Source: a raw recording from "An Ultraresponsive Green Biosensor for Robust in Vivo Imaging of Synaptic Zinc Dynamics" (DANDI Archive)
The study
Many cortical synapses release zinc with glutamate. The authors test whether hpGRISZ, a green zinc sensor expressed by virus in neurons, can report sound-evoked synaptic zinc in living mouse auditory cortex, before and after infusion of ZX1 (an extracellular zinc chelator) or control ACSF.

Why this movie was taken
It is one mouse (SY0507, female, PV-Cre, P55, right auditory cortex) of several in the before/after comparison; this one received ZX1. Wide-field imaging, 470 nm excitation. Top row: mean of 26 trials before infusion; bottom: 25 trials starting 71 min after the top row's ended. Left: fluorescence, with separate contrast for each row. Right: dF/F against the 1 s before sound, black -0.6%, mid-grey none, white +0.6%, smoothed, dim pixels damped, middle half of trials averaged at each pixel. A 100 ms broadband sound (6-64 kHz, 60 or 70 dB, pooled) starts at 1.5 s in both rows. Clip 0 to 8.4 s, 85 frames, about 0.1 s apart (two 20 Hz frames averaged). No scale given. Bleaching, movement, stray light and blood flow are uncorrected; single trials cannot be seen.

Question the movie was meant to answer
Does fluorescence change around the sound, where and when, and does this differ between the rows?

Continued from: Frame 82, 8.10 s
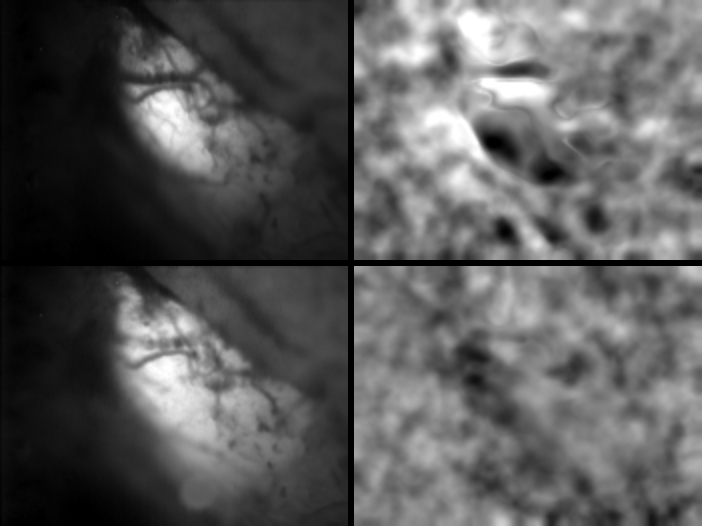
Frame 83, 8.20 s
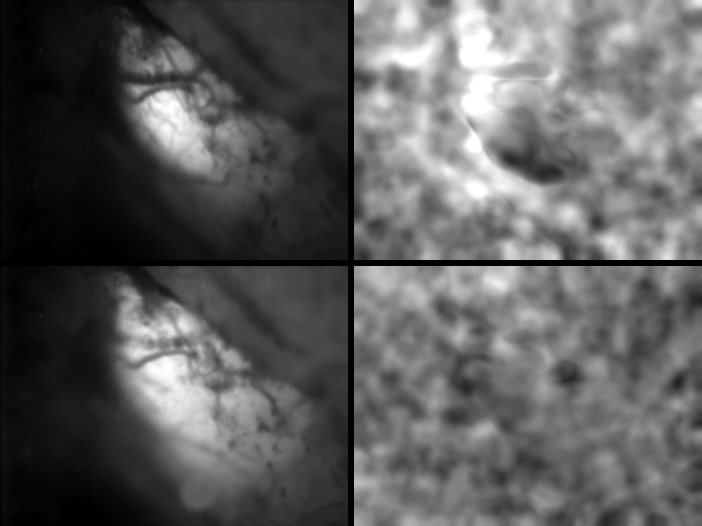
Before ZX1, auditory cortex brightens broadly within 0.1 s, more than 6 s after the sound, with no sign of renewed zinc release. The horizontal vessel's dark upper border turns bright and the band below it dims, yet the vessel has hardly moved across its length, so this is mainly added brightness rather than tissue sliding back. A faint brightening of the dark surround supports a light or focus change, and the blur of the previous frame lessens. A small outward shift of the expressing tissue happens at the same time and would help the flank and rim brighten where the vessel meets them. The two deep dark spots soften into one weaker band at the lower end of the brightest tissue, so they were probably not two fixed cortical sites. Slower haemoglobin absorption could still add to that band.

After ZX1, the mild flank darkening fades toward baseline. A compact dark spot remains among the vessels, probably from local vessel movement or calibre change, and no tissue-wide rise appears.

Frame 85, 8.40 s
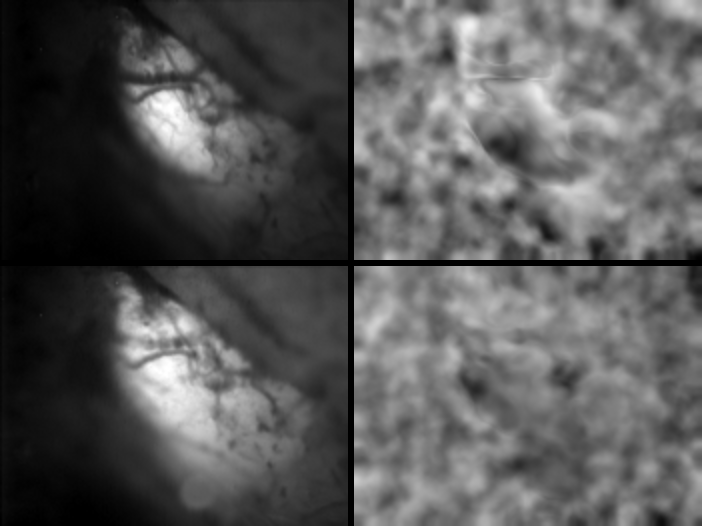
Before ZX1, auditory cortex ends the clip almost 7 s after the sound with most of its displacement gone, but without returning fully to its pre-sound state or showing a rise that fits zinc release. The bright patches where the horizontal vessel meets the outer flank last through 8.3 s and largely fade by 8.4 s, as the tissue's small outward shift relaxes. The darkening at the lower end of the brightest tissue meanwhile gives way to a patch midway along the flank, and the inner, vessel-rich edge brightens, as a renewed inward movement would produce. About 0.4% darkening remains in the brightest tissue, more than the remaining shift should cause, so slower haemoglobin absorption may contribute.

After ZX1, small dark spots persist among the vessels and beside the flank, probably local vessel movement or calibre change.

The rise that began at 1.7 s, about three times larger before ZX1 than after, remains the best zinc candidate, because movement cannot account for it. Flavoprotein fluorescence would follow much the same course, and this one mouse, with unequal movement between rows, cannot by itself establish that chelation reduced it.

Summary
In cortex, many intracortical neurons release zinc with glutamate. Sound should recruit them through thalamic input and recurrent firing, and hpGRISZ should brighten as zinc binds outside the cell. Before sound, both rows show the same slow drift of the brain, but it marks the steep edges of the pre-ZX1 tissue more strongly (0.2 to 1.2 s). No clear rise appeared during the sound. Before ZX1, the dimmer, vessel-rich tissue brightened from 1.7 s, held near 0.3% from 1.8 to 2.5 s and stayed about 0.2% up to 4.4 s. A focus at its lower margin reached about 0.5% and faded only slowly, reaching baseline by 7.9 s. From 2.6 s the brightest tissue darkened, by up to 1.4% at 5.8 s. This followed the sideways shift of the horizontal vessel closely (r about 0.95); the shift explains roughly two-thirds of it, and haemoglobin may add the rest. The displacement almost cleared at 4.1 s, returned, and largely decayed by 8.4 s. After ZX1, the vessel-rich tissue rose by only about 0.1% (2.0 to 2.8 s), and later changes were patchy flank darkening (from 3.0 s) and small changes among the vessels.

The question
Yes, with limits. Fluorescence changes after sound before ZX1: a rise from 1.7 s in vessel-rich tissue and its lower margin, then larger changes in the brightest tissue. After ZX1 the early rise is about one-third as large (compare rows at 1.8 to 2.4 s). A shift of the measured size could not produce it and would slightly darken the margin. In three companion ZX1 mice, the early rise also fell to about a third or less, whereas in one ACSF mouse it did not fall. This supports, but does not prove, a zinc contribution. Flavoprotein fluorescence starts at 0.2 to 0.3 s and peaks near 0.6 s in mouse auditory cortex (PMC3714279), almost the same course, and ZX1 itself changes sound-evoked activity, lowering it in principal neurons (PMC5876454). The strongest difference, at 4.8 and 5.8 s, is mainly displacement and no test of chelation; in the ACSF mouse, too, a late darkening weakened in the second session.

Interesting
1. The early rise favours dim, vessel-rich tissue over the brightest expression and extends into dim tissue beyond it. It might mark a more strongly driven or zinc-richer auditory field; autofluorescence, scattered light or low baseline fluorescence could also produce this. Low confidence. Test with tone maps, ZnT3-knockout mice and a zinc-insensitive sensor.

2. The late displaced state grows about a second after sound and is much stronger before ZX1, but continues a drift that began before the sound. Sound can trigger whisking and body movement in mice (PMC13326863), and blood-volume swelling is another possibility. Movement is nearly certain; its link to sound is not. Test with silent trials, face and pupil video, and green reflectance imaging, with motion registration.

3. Between rows, the horizontal vessel becomes paler and broken, and glow spreads beyond the flank. Infusion may have altered vessel calibre, tissue swelling or focal depth. The change is visible, but its cause is uncertain, and unequal contrast makes the glow hard to judge. Softer edges also make equal movement look smaller after ZX1. Test by two-photon vessel imaging through ZX1 and ACSF infusions.

